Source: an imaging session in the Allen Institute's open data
# At the top of visual cortex, each kind of scene has its own cells, and so does a blank screen

When the mouse in this session stopped watching a film and began watching flashing spots, the uppermost excitatory cells of its visual cortex produced about as much activity as before. But different cells produced it. Photographs brought out a third set, small gratings a fourth and large gratings a fifth. Even a blank screen was not a rest. Most cells fell quiet, while eight of the 355 switched on, fired again and again for five minutes and supplied nearly three quarters of the activity.

This sheet of cortex behaves like a theatre company that changes its cast with each play. Whatever pattern is on the screen, running roughly doubles the output of the cast on stage, and hardly alters who belongs to it.

## The tissue and the experiment

Primary visual cortex (V1) receives signals from the eye by way of the thalamus. Its outermost layer, layer 1, is mostly neuropil, a felt of dendrites and axons that includes feedback from other cortical areas. Directly beneath lie the first pyramidal cells of layer 2. They are known to be hard to drive: the fraction of neurons responding to gratings nearly doubles between superficial layer 2 and layer 4 (O'Herron et al., 2020, eNeuro).

This session, from the Allen Institute's V1 Deep Dive project, straddles the border of layers 1 and 2. A 91-day-old female mouse carried the calcium indicator GCaMP6s in her excitatory neurons. Six planes, nominally 50 to 130 µm deep, were each imaged about six times a second for an hour. The top plane held five active cell bodies and the bottom one 203. Many appeared in two planes, and counting each once leaves 355 cells. Their signals are given as ΔF/F, the percentage rise in fluorescence after removing the glow of the surrounding neuropil. "Activity" counts only clear calcium events, and so favours bursts of spikes.

The head-fixed mouse had no task and ran 41% of the time. She saw drifting gratings that filled the screen (2 s each, with 1 s of grey between), the same gratings confined to a 30° patch, sparse bright and dark spots, photographs flashed about three a second, and a two-minute film. Each kind came in two showings, roughly 15 to 45 minutes apart. The first showing of photographs looped 12 pictures and the second used 118. There was also one five-minute stretch of uniform grey.

## Each kind of stimulus recruits its own cast

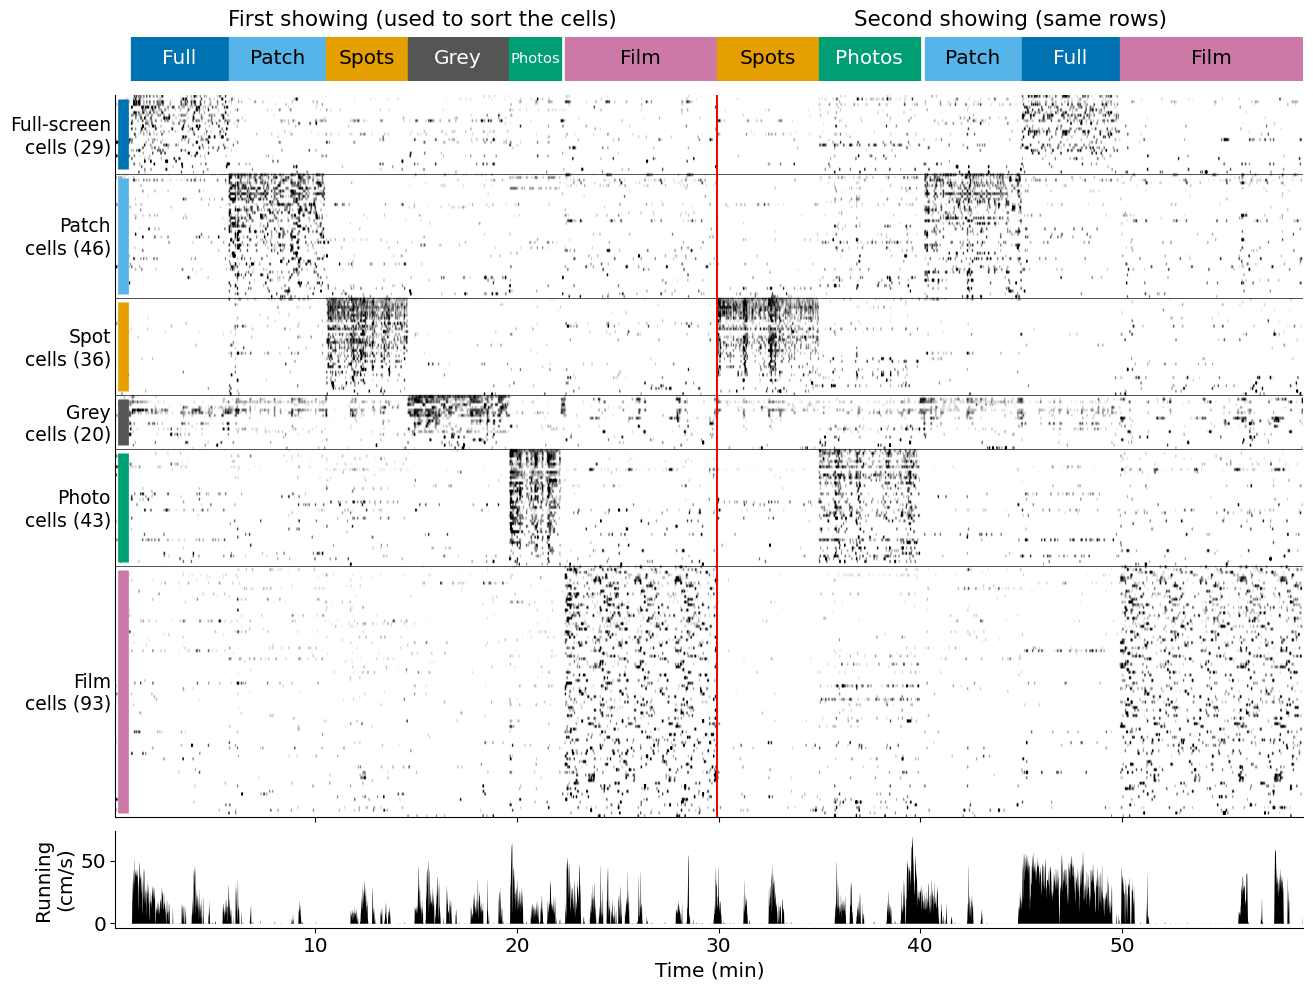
*Each row is a cell, and dark marks are its activity, scaled to its own range. Cells are grouped by their favourite stimulus in the first half hour. The five pattern groups return in the second half hour, although the order of the stimuli has changed. The long grey stretch was not repeated.*

Of 267 cells that were active at least ten times in the first showings, 93 favoured the film, 46 the grating patch, 43 the photographs, 36 the spots, 29 the full-screen gratings and 20 the grey screen. In the second showings 83% had the same favourite, against 21% expected by chance (for grey, the two halves of the one stretch served as showings). With the six kinds weighted equally, the typical cell gave that favourite 76% of its activity, or about half if faint fluctuations are counted too. Running did not create the groups, since 84% of cells had the same favourite whether the mouse ran or stood still.

The casts were intermingled. Close neighbours shared a favourite 23% of the time, which is within the range of chance, and the mix did not change detectably with depth.

The surprise is that the two natural stimuli did not share a cast. A cell's activity during the film said nothing useful about its activity during photographs (rank correlations across cells of −0.17 to 0.05). This was more than each cell liking one particular picture. Cells active in the film's first minute tended to be active in its second minute (0.39), and cells active for one set of 12 photographs tended to be active for the remaining photographs (0.50). Something common to each kind of stimulus selects the cells, and it could be as plain as brightness or contrast, which could not be compared.

The spot cells offer a clue. In 41 cells the spots revealed a receptive field, the small region of the screen that excites a cell. These cells, picked for answering spots, averaged 7.5% ΔF/F during spots, 0.9% during the patch and only 0.3% during full-screen gratings. They may need a feature much smaller than the patch, with an empty surround. For film and photographs, one might guess that film cells are slow and need a scene to persist. That guess found little support: among cells that also answered gratings, those leaning to the film reached half their response in 0.5 s and those leaning to photographs in 0.4 s, with no reliable trend.

The casts are strong biases with leaky borders. More than half the cells (56%) were measurably locked to at least two kinds of pattern, and 277 followed the film at least faintly. An earlier Allen survey also found cells that answer only some kinds of stimulus (de Vries et al., 2020, Nature Neuroscience). The probable mechanism is that cells receive overlapping input but fire hard only when size, contrast and timing all suit them. The indicator, which favours bursts, then sharpens the division further.

## Eight cells own the blank screen

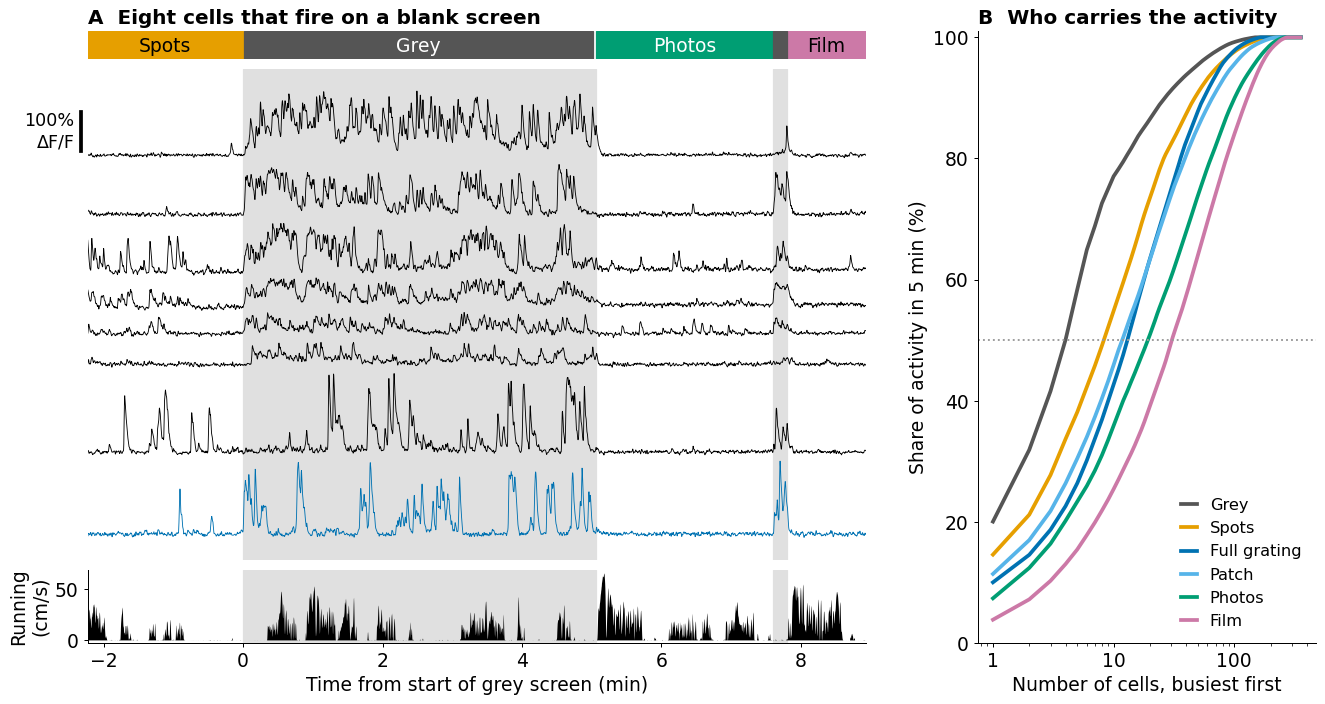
*A: the eight cells most active on grey, with blank periods shaded. The blue cell fires when the mouse is still. B: how many cells it takes to account for the activity under each stimulus.*

Averaged over all cells, activity was 1.1% ΔF/F on the grey screen and 1.3% during the film. That similarity hides a complete redistribution. In five minutes of film, it took 31 cells to supply half the activity. Gratings took about 13 and spots about eight. On grey it took four, and 58% of cells had no detectable event at all.

Eight cells, about 2% of the population, carried 73% of the grey-screen activity, or about half if the faint fluctuations of all cells are counted too. Each was active for 56–100% of the period, compared with an average of 2% for the rest. As a group they reached half their plateau about 0.9 s after a pattern vanished, and they were still firing in the fifth minute, so this was no brief rebound.

The same eight supplied 75% of the activity in two other blank pauses of 12 and 15 s, one of them 20 minutes later, although the busiest of them barely joined in. In the 45 s before the very first grating, when the screen had apparently just lit up, they supplied only a third. Their dominance may therefore depend on what the eye has recently seen.

Every kind of pattern suppressed them. Their combined activity fell by 95% during photographs, 92% during the film, 89% during spots, 86% during full-screen gratings and 77% during the patch. The spots are the remarkable case, because they covered only about 5% of an otherwise grey screen. Suppression held both in running (58–94%) and in stillness (82–97%), and the pupil was the same size during grey as during the preceding spots. The eight lay well apart from one another, and six showed the ordinary bright ring and dark nucleus of a healthy labelled neuron. In the whole population, 18 cells (5%) dimmed reliably during gratings, five of the eight among them.

The eight also reported behaviour. On grey, six were more active during running and one was indifferent. The last did the opposite, dropping from 63% ΔF/F in stillness to 2% in running. It repeated this in the two pauses, firing when the mouse stood through one and staying almost silent when she ran through the other.

Other work suggests a circuit. Inhibitory neurons containing the peptide VIP are active during running and suppressed by high contrast. The somatostatin neurons that they inhibit respond at high contrast. Layer 2/3 also holds more pyramidal cells that prefer low contrast than deeper layers do (Millman et al., 2020, eLife). A reasonable guess is that the eight are extreme members of that group, with a steady excitatory drive that almost any pattern overrules through inhibition. They might instead inherit their behaviour from contrast-suppressed cells earlier in the visual pathway. Six of them behave much like VIP cells, and their identity as excitatory cells rests on the genetic label alone. Either way, most of what would be called spontaneous bursting here was the specific response of a few cells to an empty scene.

## Events are rare, but they come on cue

The median cell produced 0.67 calcium events a minute, and 72% of cells produced fewer than one a minute. Among 17,229 events, the typical one peaked at 29% ΔF/F and lasted 1.8 s at half height. Sizes had a long tail: 4% exceeded 100% ΔF/F, and the largest tenth carried 38% of the signal. Only 13 downward deflections were as large as the smallest accepted event, so noise and brain motion contribute very little. At a typical moment 15 cells (4%) were active, and never more than 67.

These events are probably bursts. In three neurons of this mouse line, under comparable imaging, fewer than half of single spikes were detected even by an optimised method (Huang et al., 2021, eLife). A cell that looks silent may therefore be firing isolated spikes.

Rarity did not mean randomness. During the first three passes of the film, 108 cells responded repeatably. About half an hour later they fired at their own best moment on 90% of passes, compared with 14% at arbitrary moments. Each was strongly active for about 5 s of the 120. Together the cells marked out the film so well that half a second of late activity, matched against the early passes, identified the moment to within a second 80% of the time. Chance is 2%.

The pattern of active cells did not drift. In the still mouse, it was as similar between passes about 28 minutes apart as between passes about two minutes apart (correlation 0.65 for both), and mean activity late in the session was within 5% of its early level. Gaze mattered more than time. Similarity fell from 0.70 when the eye pointed the same way on two passes to 0.57 when it pointed most differently. Some apparent cortical noise is thus probably a faithful response to a shifted retinal image. The likely picture is a cell that sits well below its burst threshold until one particular conjunction of features pushes it well above.

## Enlarging a grating changes who answers

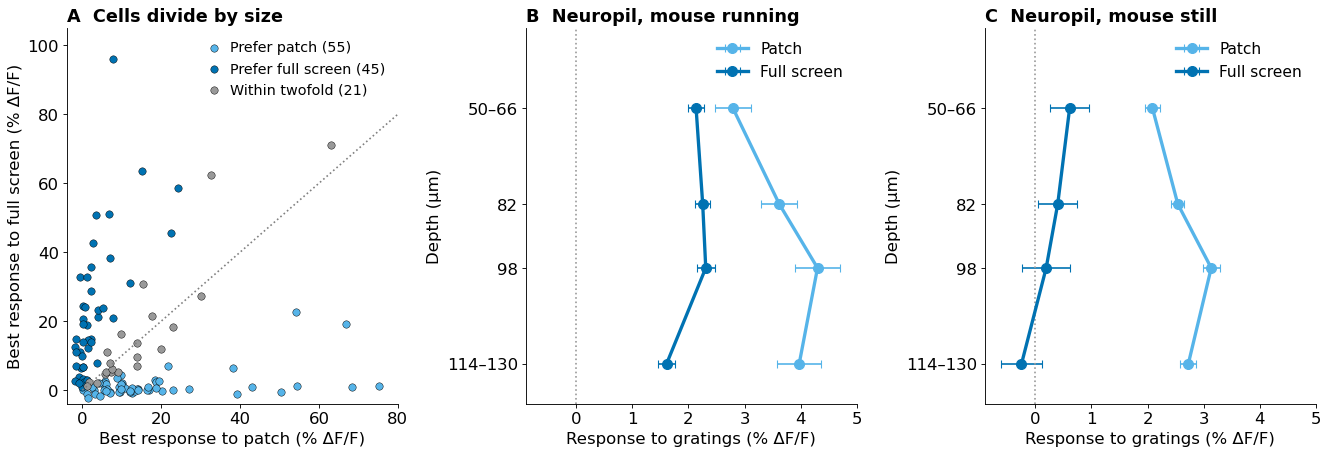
*A: the best response of each grating-tuned cell to the two sizes, measured on trials not used to choose its best grating. B and C: neuropil responses at each depth, relative to the preceding grey gap, with standard errors across trials.*

V1 neurons typically respond less when a stimulus spreads beyond their receptive field. This surround suppression depends partly on somatostatin neurons (Adesnik et al., 2012, Nature). If it were the whole story, the full-screen grating would produce a weaker copy of the response to the patch.

Instead the cells split two ways. Of 121 cells tuned to gratings, 55 responded at least twice as strongly to the patch, 45 at least twice as strongly to the full screen, and only 21 fell between. Size preference was stable from one showing to the next (correlation 0.81). The 29 cells tuned at both sizes kept their preferred orientation, with a median difference of 7°. Size thus largely determined whether a cell responded, and barely changed which orientation it signalled.

Running could have produced a false split, because the mouse ran on 81% of full-screen trials and only 25% of patch trials. But the split survived among running trials alone. Forty cells tuned to the patch fell from 24% to 10% ΔF/F when their preferred grating filled the screen. Thirty-two cells tuned to the full screen fell from 35% to 13% when it shrank.

The patch cells probably feel ordinary surround inhibition. The full-screen cells may need excitation pooled over a wide area, through horizontal or feedback connections. Alternatively, the patch may have missed their receptive fields. It appears to have covered the centres of 38 of the 41 fields that could be mapped, and size preference did not vary across the imaged area, which argues against a simple miss. But few full-screen cells had mappable fields, so the question stays open.

## The neuropil's preference for small gratings fades toward layer 1

The neuropil pools the signals of many excitatory axons and dendrites, and it showed a gradient with depth. During running, its response to the full screen was 41% of its response to the patch at 114–130 µm. That figure rose to 54% at 98 µm, 62% at 82 µm and 77% at 50–66 µm. From 98 µm upward, the change came from a shrinking response to the patch (4.3% to 2.8% ΔF/F), while the response to the full screen stayed near 2.2%. Absolute values differed between the two showings, but the gradient appeared in both. It also held for 21 of 24 shallow sites when each was compared with the tissue most nearly beneath it.

In the deepest neuropil of the still mouse, the patch evoked 2.7% ΔF/F, whereas a grating covering the entire screen evoked no net rise (−0.3 ± 0.4%, from only 35 trials). Running lifted both by a similar amount, to 4.0% and 1.6%, which made the suppression proportionally weaker. This fits electrical recordings showing that locomotion weakens surround suppression (Ayaz et al., 2013, Current Biology).

Cell bodies, few of which lay in the top two planes, showed no such depth trend in size preference (correlation −0.03). The gradient may therefore reflect a changing mix of fibres. A plausible guess is that the fibres of local, patch-preferring cells thin out toward the surface, leaving long-range axons that care less about size. Neuropil signals cannot identify their source, however, and dilating blood vessels can dim them, so this is the least secure finding.

## Running doubles the cast that is already on stage

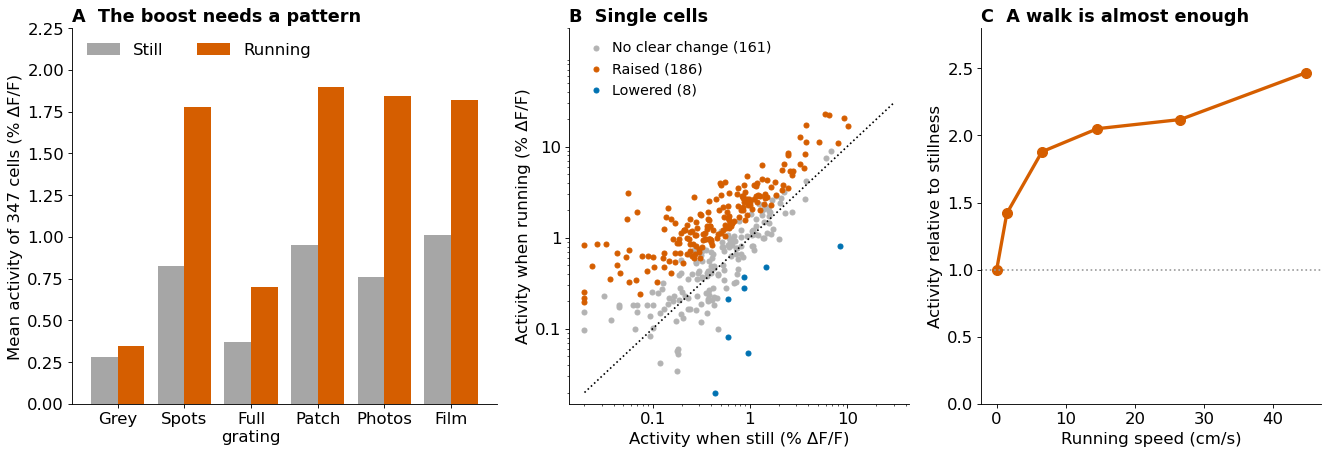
*A: mean activity in stillness and running, leaving out the eight blank-screen cells, six of which are boosted even without a pattern. B: all 355 cells, compared within the same stimulus periods. C: activity against momentary speed during spots, patch, photographs and film.*

Running multiplied activity by 1.8 to 2.4 under each of the five kinds of pattern. With the film matched moment for moment, the factor was 1.85. On grey, the 347 ordinary cells changed by a factor of only 1.2, indistinguishable from chance, and their event rate did not move (0.33 a minute when still, 0.32 when running). For these cells, running amplified visual drive and supplied almost none of its own. This also argues against movement of the brain as the cause.

The effect was nearly all in one direction. Running raised activity in 186 cells (52%) and lowered it in eight, where about nine in each direction would be expected by chance. The stillness-loving cell described above is thus a real rarity. The median cell's activity rose 2.1-fold, with the middle half of cells between 1.2 and 3.4. Events became 60–95% more frequent, while their typical height barely changed, from 27% to 29% ΔF/F. Cells stayed about equally loyal to their favourite stimulus, giving it 79% of their activity in stillness and 76% in running.

The boost rose steeply at low speeds and then flattened. Moments at 3–10 cm/s gave a factor of 1.9 (1.6 in the few walks that stayed that slow), and running above 35 cm/s gave 2.5. The boost was half developed 0.6 s after the mouse set off and gone about 2 s after she stopped.

Arousal, as read from the pupil, explained only part of it. At the same moderately wide pupil, activity was 1.9 times the resting level during running and 1.1 times during stillness. Very wide pupils in a still mouse did bring it to 1.4. Rapid eye movements did not account for it either, since the factor was about two with or without them.

Excitatory cells in V1 are known to respond to locomotion during visual stimulation but much less in darkness (Pakan et al., 2016, eLife). Here even a lit screen was not enough for most cells. Yet six of the blank-screen cells together doubled their activity on grey when the mouse ran, so running seems to amplify whatever already drives a cell. The probable mechanism is a modulatory input that raises excitability, so that inputs already close to threshold trigger bursts more often.

## What this suggests

In this one mouse, the top of layer 2 averaged 1.1–1.3% ΔF/F for five of the six kinds of stimulus, while handing that activity from one small group to another. The total was not fixed, however. Running doubled it, and with running matched, full-screen gratings drew less than half as much as the other patterns. Shared inhibition that lets only the best-driven cells burst would explain the similar totals, the changing casts and the release of a few cells when the screen empties. No identified inhibitory neuron was recorded, so that remains a hypothesis.

Cells that never became active are missing from the count, which makes the true population sparser still. Even so, full-screen gratings alone would have shown tuning in just 18% of these cells, whereas 95% followed at least one of the five kinds of pattern. Among these active cells, most that would seem unresponsive in a standard test were waiting for a different kind of scene.

